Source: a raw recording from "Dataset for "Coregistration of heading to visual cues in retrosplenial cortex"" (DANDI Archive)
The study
The authors ask how posterior dysgranular retrosplenial cortex aligns the sense of heading with visual landmarks. Awake mice are head-fixed under a two-photon microscope inside a round, air-floated chamber with visual cues on its wall, and calcium activity is imaged through a cranial window.

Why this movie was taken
It is one of many recordings, collected across mice and rotation conditions, and was not chosen for what it shows. A motor turns the chamber (wall and floor) around a female mouse, SKKS090; this is within the first rotation block, lit according to the protocol. Excitatory neurons express GCaMP6s (Slc17a7-Cre transgenic; brighter when calcium rises with firing). One grey fluorescence panel, 1.63 µm per pixel (about 780 µm across), 150 frames from 0 to 59.6 s, 0.4 s apart; timing assumes 10 raw frames/s as in the paper, although the file states about 20. Heading starts at 2 degrees and increases steadily; full turns end at 18.2, 36.6 and 55.2 s. Cue positions are not recorded. Each frame averages 4 raw frames, so fast changes are blurred. The view is a central crop, lightly smoothed, with fixed contrast. Sideways motion was corrected; focus shifts remain, and bleaching was not corrected. The clip is an excerpt of a longer recording.

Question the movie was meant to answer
Does the activity of individual neurons vary with heading relative to the chamber, and does any pattern repeat from turn to turn?

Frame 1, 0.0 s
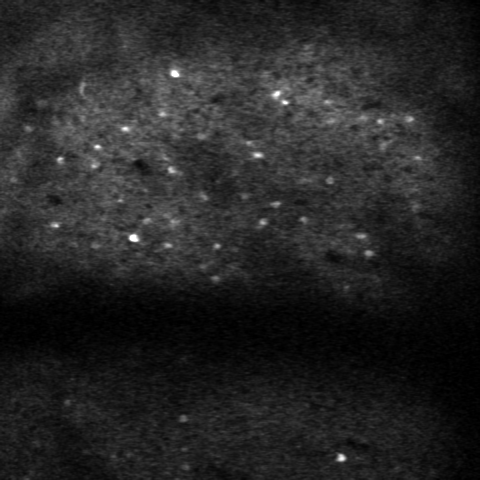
Excitatory neurons of the retrosplenial cortex fill this field, probably in both hemispheres: the broad dark band is most likely the midline, where the superior sagittal sinus absorbs light above the tissue. Smaller dark spots and streaks are probably vessels. Spiking opens voltage-gated calcium channels, and GCaMP6s in the cytoplasm binds the incoming calcium and brightens, decaying over about a second or more, so each soma reports a smoothed trace of recent firing.

In other work, this cortex receives visual input and head-direction signals from the anterior thalamus, and some of its neurons fire at particular headings relative to landmarks. Here the head is fixed and the chamber turns, so the vestibular organs sense no rotation; any tuning must come mainly from moving cues, the turning floor underfoot, or the animal's own behaviour. Three full turns will test whether a cell's activity returns at the same heading.

At 2 degrees, activity looks sparse: a few somata are very bright, some two dozen are moderately so, and most of the population merges into diffuse neuropil, the mixed signal of dendrites and axons. One frame cannot separate firing from high resting calcium or strong indicator expression, so the brightest cells are not yet evidence of tuning.

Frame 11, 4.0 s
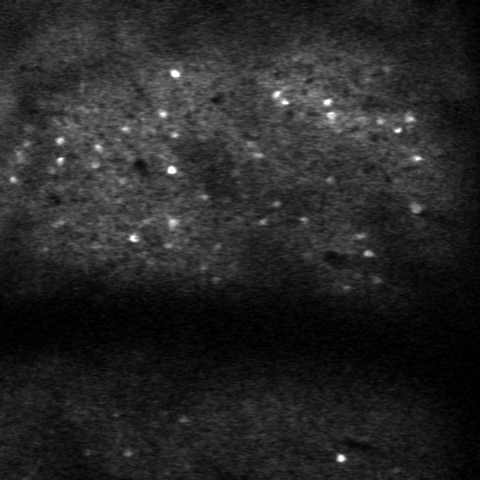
A first group of excitatory neurons has been recruited as the chamber turned through about 80 degrees. A soma left of the dark central patch and another above it brighten by 2.0 s and stay bright, the left-edge cell follows by 2.4 s, a third between the first two and a far-right cell emerge from about 3 s, and a pair toward the upper right is strongest at 4.0 s. Most onsets crowd between about 40 and 70 degrees while hardly any cell dims as fast, so a shared drive may recruit them, although their staggering shows that they do not fire as one.

Meanwhile other cells dim over several seconds, including the soma right of the central patch and, partly, the very bright one nearer the midline. This fits calcium clearance and slow GCaMP6s unbinding after firing drops. Rises and falls occur side by side, so a uniform brightness change cannot explain them, though a slight focus shift may affect some cells.

The brightest upper soma barely changes, and the one across the midline brightens by about a quarter by 2.0 s and holds; both are near the top of the display range, which hides further change. A sequence in one pass could reflect heading, elapsed time or behaviour; the next turn can help separate these.

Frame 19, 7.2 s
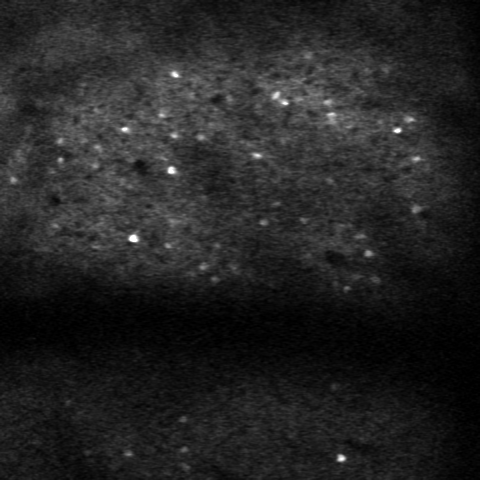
The active group keeps changing as the chamber turns from about 80 to 145 degrees. The soma right of the dark central patch, which had dimmed by 4.0 s, brightens abruptly at 5.6 to 6.0 s and is fading by 7.2 s, as expected if a short burst let calcium in quickly and GCaMP6s then released it slowly. A cell at the upper edge of that patch appears by 6.0 s, and one farther left becomes bright over the same period.

Cells active earlier decline on different schedules: the upper-right pair fades, its upper member most, while the soma well above the patch holds until 6.0 s, then falls. Several upper cells dim together at the end, so a slight focus shift may contribute there.

The soma left of the patch stays bright across more than 90 degrees, too broad for sharp tuning. The rebrightening of the cell on the right argues against a single narrow preferred heading for it, though behaviour could have driven either episode.

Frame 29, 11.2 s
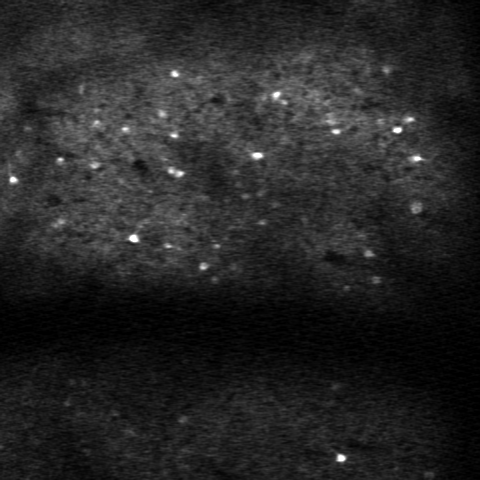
A second group of neurons is recruited together as the chamber turns from about 145 to 220 degrees. The soma left of the dark central patch, bright for most of the turn so far, fades between 7.2 and 9.2 s. Its close neighbour on the patch side appears at 9.2 s and outshines it by 10.0 s. These adjacent cells therefore follow different schedules, which suggests that their inputs differ, although a slight focus shift could favour one over the other.

Between 10.0 and 10.8 s, near 210 degrees, several cells rise almost at once: the soma right of the patch surges for its third bright episode within one turn, a cell at the left edge and one at the upper right become bright, and a soma beside the midline lights up. Almost no cell falls at that moment, which favours shared excitatory drive over a change of focus. The left-edge cell also brightened near 50 degrees, so it has already had two episodes in this turn. Repeated bursts fit several headings or cues, or changing behaviour, better than a single preferred heading.

The cell farther left brightens at 10.0 to 10.4 s and weakens again. The persistently bright somata, including the one across the midline, still show little dependence on heading.

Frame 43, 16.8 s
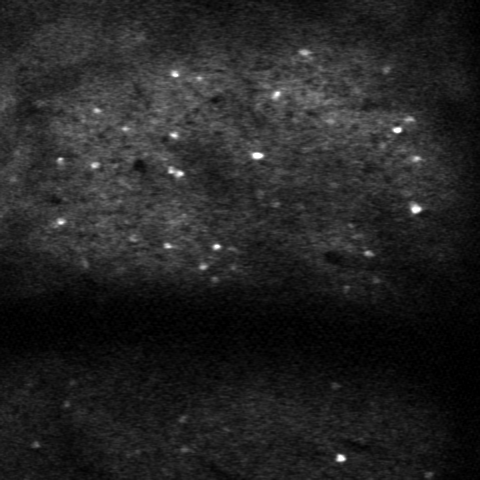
The active group turns over again as the chamber moves from about 220 to 330 degrees. The very bright soma nearer the midline declines from 12.0 s and is almost lost in the neuropil by 16.0 s, so its earlier brightness was mostly calcium, not just strong indicator expression. Its fall over about 4 s probably reflects firing that tapers off as well as calcium clearance. The left-edge cell fades over a similar period, while a cell at the far right climbs from a dim ring, its nucleus probably free of GCaMP6s, to one of the brightest somata.

The adjacent pair left of the dark central patch trades places twice: the outer cell dominates from 12.0 to 14.8 s, the patch-side cell again by 16.0 s. This strengthens the case for different inputs.

The soma right of the patch now stays bright across more than 100 degrees. Several upper cells dim at 14.8 s and recover together at 16.0 s, which could be shared drive or a focus shift.

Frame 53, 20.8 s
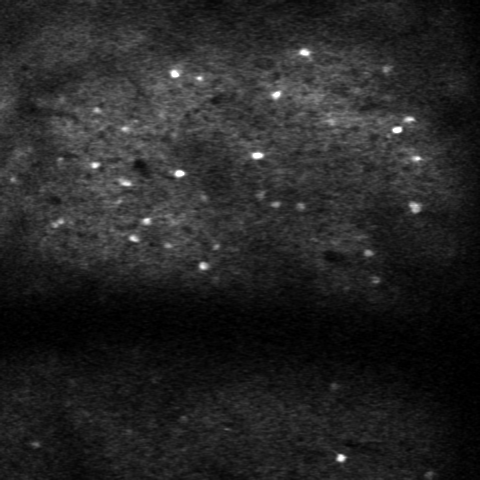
The chamber completes its first turn at 18.2 s and reaches about 50 degrees again, and the first overlap with turn one is mixed. The patch-side cell of the adjacent pair brightens strongly, while its outer neighbour fades into the neuropil by about 19 s. At similar headings in turn one, the outer cell was the bright one, so the pair's alternation does not simply follow heading. Time-varying input or behaviour may contribute.

Below and left of the patch, cells become active one by one. The very bright soma nearer the midline, which had sunk into the neuropil by 16 to 17 s, returns between 18.4 and 19.6 s and then weakens, so its silence was a pause in firing rather than loss of the cell. A second flashes at 17.6 s and returns by 20.0 s, and a third, quiet throughout turn one, emerges last. Meanwhile the soma above the pair fades by 18.8 s, at least one cell near the midline declines, and the far-right cell dims. These opposite changes suggest selective firing rather than one focus shift.

The soma right of the patch stays bright across the turn boundary, so it shows no reset at the starting heading.

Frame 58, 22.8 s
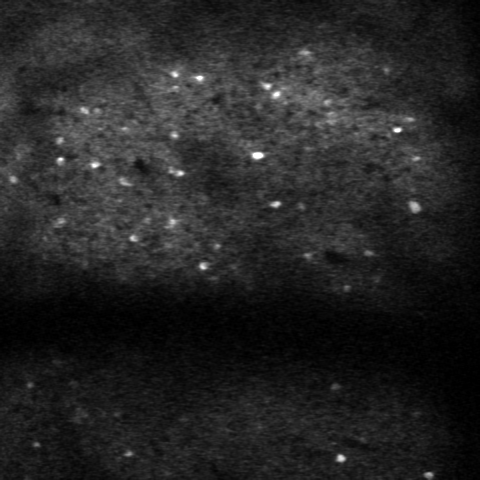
A change in imaging depth and a new round of firing probably overlap as the chamber turns from about 50 to 90 degrees. Between 21.2 and 21.6 s the topmost bright soma, several upper neighbours and the patch-side cell of the adjacent pair dim, while other somata appear near the midline and in the opposite hemisphere. The fine texture of the neuropil changes more at this step than at any other so far, and GCaMP6s normally releases calcium too slowly for a bright cell to fall that far in 0.4 s.

The outer cell of the pair brightens at that same step, so focus may contribute to the pair's alternation.

Other changes look more like firing. Gains outnumber losses over the next second, an upper soma and one below and right of the patch brighten by 21.2 s, before the step, and another emerges beside an upper bright cell by 22.8 s, after it. The left-edge cell climbs over successive frames from 20.4 to 22.4 s. It was also bright from about 50 degrees in turn one, so it is a first candidate for a repeat. The soma right of the patch stays bright throughout, although it had dimmed by about 80 degrees in turn one, so its activity does not repeat here.

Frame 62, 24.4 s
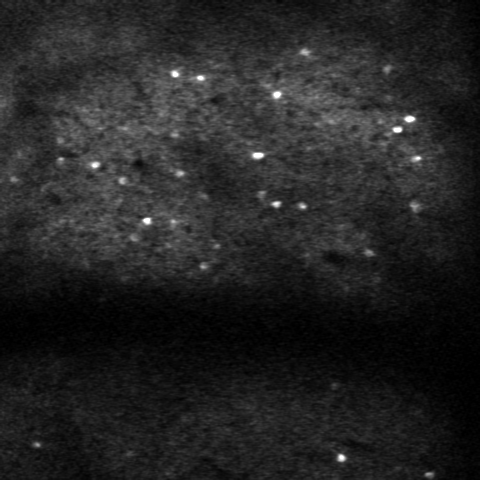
Excitatory neurons fire in a new combination as the chamber turns from about 90 to 120 degrees. A soma toward the midline, below and left of the dark central patch, jumps from near background between 23.2 and 23.6 s and stays bright, as expected when a short burst loads calcium faster than GCaMP6s can release it. At the same time the upper cell of the far-right pair begins to rise, matching its neighbour by 24.0 s. This pair lies farther out than the upper-right pair that peaked near 80 degrees in turn one, and that earlier pair is nearly silent now, so its activity does not repeat. The far-right cell that rises had several episodes in turn one, so this one does not establish a preferred heading. A cell below it and another below the patch brighten more gradually.

Several somata that appeared at the earlier focus step, near the midline and in the opposite hemisphere, now fade together, while the topmost soma partly recovers. That could be calcium decay, or focus drifting back. The soma right of the patch stays bright, still showing no selectivity this turn.

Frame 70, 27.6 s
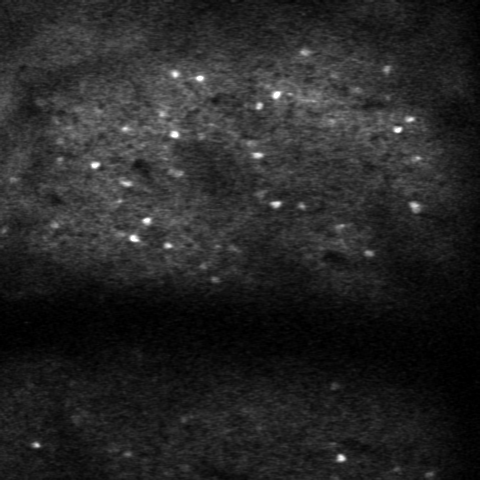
Several neurons fire late in this interval, as the chamber turns from about 120 to 185 degrees, but a focus change clouds its start. At 24.8 s many bright upper somata and one below and left of the dark central patch dim in a single step, then many recover by 26.0 to 27.2 s. That drop is too fast and widespread for calcium clearance.

Between 27.2 and 27.6 s, the cell at the patch's upper-left margin and one toward the midline brighten sharply, and another appears beside the bright upper soma, while the soma right of the patch dims. These opposite changes favour selective bursts, although a second depth shift could add to them. The upper-left cell was active over much of turn one, so its return says little about heading. The cell farther along the patch's upper edge, which appeared near 120 degrees in turn one, shows no comparable rise at that heading, so its activity does not repeat.

The upper member of the far-right pair falls and stays weaker, the latest of several rises and falls across the two turns.

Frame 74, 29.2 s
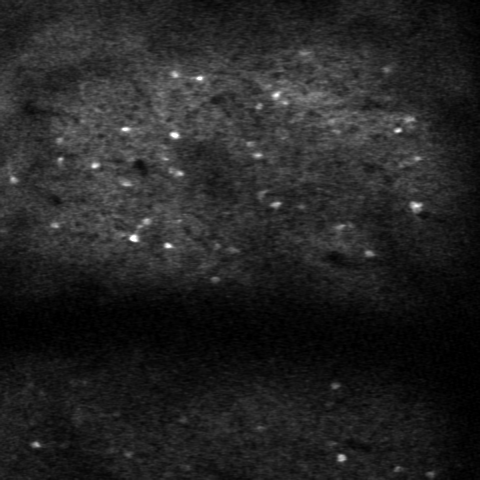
Excitatory neurons go on firing selectively as the chamber turns from about 185 to 215 degrees, but a small focus shift probably opens the interval. By 28.0 s several upper somata dim in one step and one fades into the neuropil, too fast and too widespread for GCaMP6s decay alone. Most stay dim, so part of the late brightening at 27.6 s may also have been depth-related.

A soma above and left of the dark central patch brightens at that step and stays bright, which could be firing or a better-focused cell. The left-edge cell instead rises over successive frames to 28.8 s, as does the patch-side one of two touching somata at the patch's left margin, so firing is more likely there.

The left-edge cell was also bright near 220 degrees in turn one, so it returns at nearly the same heading. It has now brightened twice in each turn, first from about 50 to 90 degrees and again near 215, roughly half a turn apart. A dim soma in the opposite hemisphere follows the same two-episode schedule. This is the closest match so far, but two passes cannot exclude coincidence or a shared influence such as movement.

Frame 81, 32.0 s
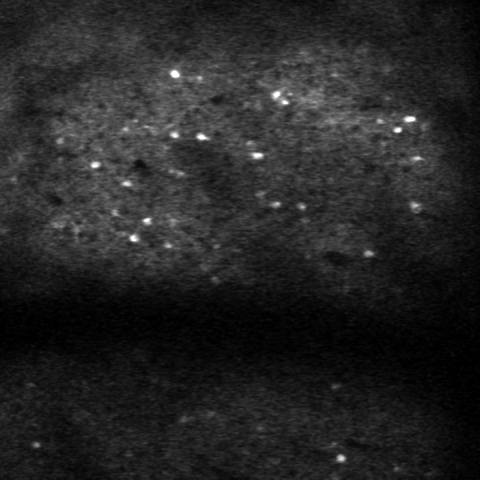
Selective firing moves to another set of excitatory neurons as the chamber turns from about 215 to 270 degrees. A cell on the dark patch's upper edge emerges at 30.4 s and brightens through 32.0 s, and the soma on the patch's right margin also climbs late, consistent with repeated spiking adding calcium faster than it clears.

The bright top-left soma returns in one step at 29.6 s. It had vanished just as abruptly at 28.0 s, and several cells that dropped with it recover at the same moment, so focus moving back explains this better than a burst. Its close neighbour fades gradually from about 30.4 s, as calcium clearance would predict.

The left-edge cell fades to near background, as it did after about 220 degrees in turn one, so its match holds, though its decline is earlier here. The far-right ring-shaped cell dims, whereas it brightened across overlapping headings in turn one. The upper member of the far-right pair surges by 31.2 s, its second rise this turn, which argues against a single narrow preferred heading, although it too had dimmed at the 28.0 s step.

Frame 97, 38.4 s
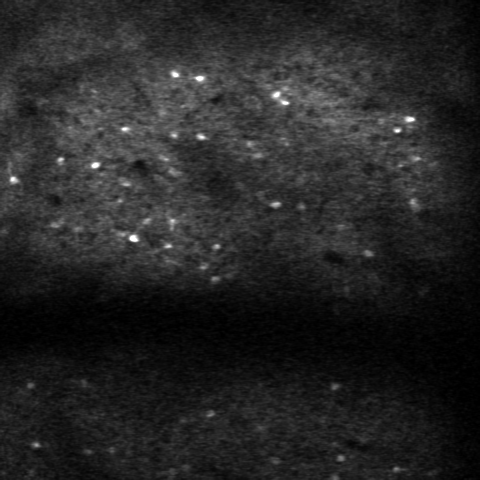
Different excitatory neurons take over as the chamber completes its second turn, moving from about 270 to 35 degrees, though depth shifts probably contribute. The dim neighbour of the bright top-left soma recovers by 34.0 to 35.2 s and stays bright, while the soma on the dark patch's right margin fades over the same period. These opposite, lasting changes fit a new bout of firing in one cell and calcium clearance in the other. The fading soma stayed bright across the first turn boundary, so that behaviour does not repeat. The soma across the midline, bright since the start, also loses most of its signal by 38 s; a fade this gradual could be falling firing or slow drift in depth.

Around 36.4 s, cells near the midline emerge while one of the lower-left bright somata dims, resembling the earlier focus changes, so firing is uncertain there. By 38.4 s, the left-edge cell has brightened sharply, together with a thin process that is probably its dendrite, which favours real firing. It also brightened between about 45 and 85 degrees in both earlier turns, so this is the third return of its early-turn episode, slightly earlier in heading. The far-right ring-shaped cell stays dim, unlike its late-turn rise in turn one.

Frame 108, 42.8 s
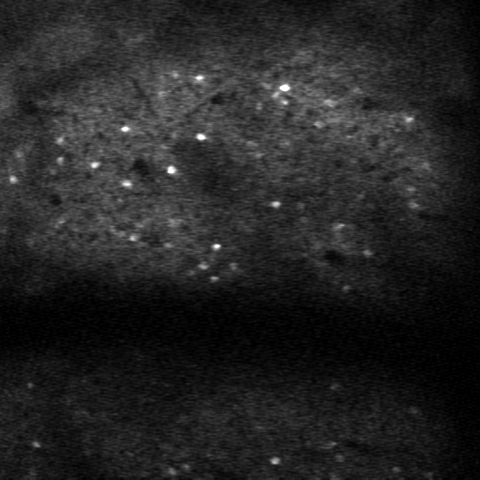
Firing shifts to new excitatory neurons as the chamber turns from about 35 to 120 degrees, with probable depth changes mixed in. At 38.8 s, near 48 degrees, the upper-right soma that flashed near 215 degrees in turn one flares while the left-edge cell is still bright, and a dim soma in the opposite hemisphere rises with them. All three were active near this heading in turn one, so their early-turn episode broadly repeats.

The soma on the dark patch's upper edge strengthens by 40.0 s and stays bright, and one in the opposite hemisphere appears by 39.2 s and persists, which suggests repeated spiking. The lower-left soma fades over several seconds, as calcium clearance would predict. By 40.8 s the close upper pair and a far-right soma dim together, so focus may contribute. A third cell just above that pair emerges by 42.0 s and becomes the brightest there by 42.8 s; it was quiet through the first two turns, so it repeats nothing.

The outer cell of the adjacent pair at the patch's left margin, dim since about 18 s, flares between 42.0 and 42.8 s. Neighbouring cells hold steady, favouring a burst, yet cells appearing near the midline leave a focus shift possible. The left-edge soma ends weaker.

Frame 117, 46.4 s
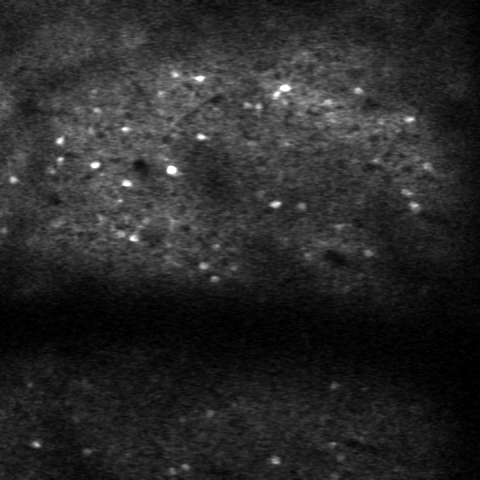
Slow calcium clearance and a temporary depth change probably overlap as the chamber turns from about 120 to 190 degrees. The soma near the midline below the dark central patch fades steadily to near background over these 3.6 s, as GCaMP6s should after firing stops. It is not the cell that jumped near 105 degrees in turn two, which lies farther from the midline and is dim here. This one was brightest late in turn one and around the second turn boundary, so its bright episodes fall at different headings.

Several other somata, left of and below the patch, dim by 43.2 to 44.0 s and rebound together at 46.4 s, while faint cells to the right of the patch appear and then weaken. Loss and return of the same cells favour focus moving away and back, and the neuropil texture changes abruptly at 46.4 s. The neuropil also brightens by about a tenth in that frame, so a shared burst of activity may add to the rebound. The outer soma at the patch's left margin stays bright throughout.

A top-left soma brightens by 44.0 s and fades by 46.4 s, which could be a burst, but its timing matches the focus excursion.

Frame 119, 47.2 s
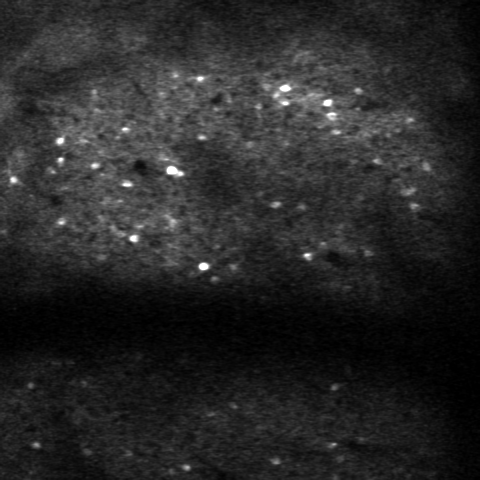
The largest recruitment of the recording so far unfolds as the chamber turns from about 190 to 205 degrees: some twenty somata brighten against seven that dim, and the neuropil brightens with them. A soma beside the midline, below the dark central patch, jumps to one of the brightest by 46.8 s and holds, as a burst would produce. It also switched on near 215 degrees in turn one, but not in turn two. A stack of three at the upper right recruits over successive frames: the top soma by 46.8 s, then the two below it by 47.2 s. The upper two are the pair that peaked near 80 degrees in turn one, now active at another heading. The lowest flashed near 215 degrees in turn one and glowed weakly there in turn two, so it repeats.

The left-edge cell also strengthens, as it did near 215 degrees in both earlier turns. At the patch's left margin, the smaller, patch-side soma lights up by 47.2 s while its outer neighbour stays bright; it rose between about 185 and 220 degrees in each earlier turn, but at other headings too.

Meanwhile several somata dim and the neuropil texture has just shifted, so movement of the brain in depth probably accompanies the firing.

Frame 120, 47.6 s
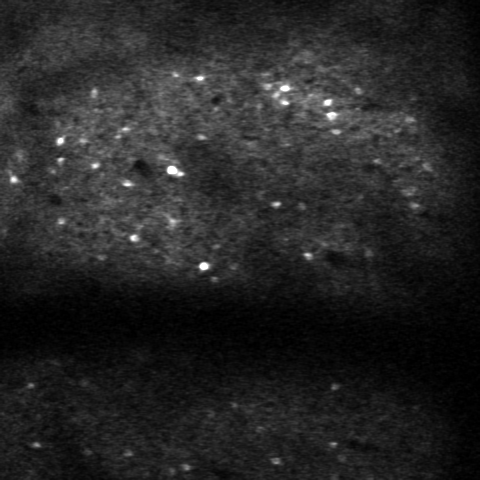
The set of active excitatory neurons barely changes as the chamber turns only about 8 degrees, to roughly 213. The two touching somata at the dark patch's left margin and the bright soma beside the midline hold their brightness. Because GCaMP6s decays over a second or more, this fits either continued firing or calcium lingering from a burst that has already ended, and 0.4 s cannot separate the two.

The clearest rise is in the upper-right cluster, where the middle of three stacked somata brightens further while the one above it stays steady. This extends its staggered recruitment and probably reflects continued spiking in that cell. A soma above and left of the patch dims modestly, as does one near the midline to the right; both changes are small enough to be calcium decay or slight focus drift. The possible match of the smaller touching soma near 207 degrees still stands, but a held signal adds no new evidence for tuning.

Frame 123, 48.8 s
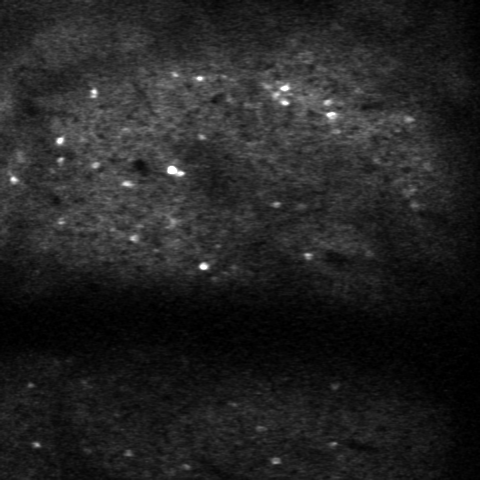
Calcium is declining in several excitatory neurons as the chamber turns from about 213 to 236 degrees, while a few others stay active. The lower-left soma, one below and right of the dark central patch and the top of the three stacked upper-right somata all dim over these frames. That pace fits firing that has dropped while GCaMP6s slowly releases calcium, although drifting focus could contribute because the fading cells are widely scattered. In the stack, the bottom cell also fades while the middle one holds, so the recruitment seen a second ago is already breaking up cell by cell.

The touching somata at the patch's left margin stay bright, probably through continued spiking. A soma toward the upper left flickers but ends clearly brighter, against the general decline, so firing is likely there. It is not the top-left cell that returned near 223 degrees in turn two, which lies closer to the midpoint of the field and is dim now, so it gives no evidence of a repeat.

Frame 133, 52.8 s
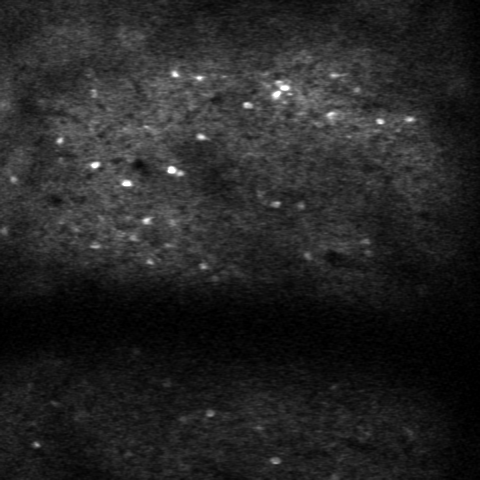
Firing passes between excitatory neurons as the chamber turns from about 236 to 313 degrees, before a probable depth change complicates the end. The soma on the dark central patch's upper edge brightens at 49.2 s, near 247 degrees, and stays bright. It emerged near 240 degrees in turn two, so that onset nearly repeats, but it was dark there in turn one and bright at many other headings, so exclusive tuning is doubtful.

The smaller touching soma fades after 50.0 s while its larger neighbour stays bright, so their activity separates. The bright soma beside the midline fades over about 3 s, consistent with calcium clearing after firing fell, as a cell farther left climbs, with a brief dip, to 51.6 s.

Between 52.0 and 52.8 s, scattered somata appear together near the midline, above the patch and at the upper right, while some in the opposite hemisphere fade, so focus probably contributes. The ring-shaped far-right cell that rose late in turn one stays at background, so that late-turn rise has not returned; the cell that brightens to the right is a different one.

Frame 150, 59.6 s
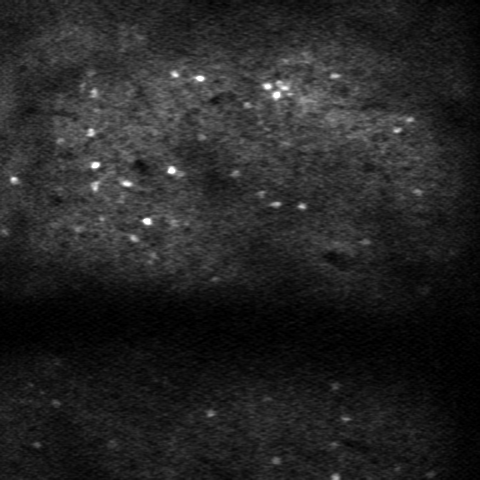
Excitatory neurons keep trading activity as the chamber completes its third turn, moving from about 313 to 85 degrees. The smaller touching soma at the dark patch's left margin revives by 54.0 s, rivals its neighbour until 56.0 s and fades by 57.2 s. This extra episode weakens its match near 207 degrees. In the upper-right cluster, a left-hand soma emerges by 54.0 s and peaks around 57 to 58 s, suggesting renewed spiking, while the upper-edge soma dims steadily, as calcium clearance predicts.

The lowest soma of the upper-right stack lights again from 56.4 to 58.8 s, between about 27 and 75 degrees, much as it did early in turns one and three. The left-edge cell, never fully quiet this turn, brightens again by 59.6 s, near 90 degrees. Some somata dim at 57.2 to 58.4 s and recover at 59.6 s as others do the reverse, so focus probably contributes.

Across three turns most neurons show no pattern tied to heading. A few, clearest in these two cells, tend to brighten twice per turn, near 40 to 100 degrees and again near 200 to 240. In other work, some dysgranular retrosplenial cells have two opposite preferred directions after experience of two-fold symmetric spaces (PMC6055052, PMC9761682). The cue layout here is not recorded, and a movement repeating with the rotation could produce the same rhythm.

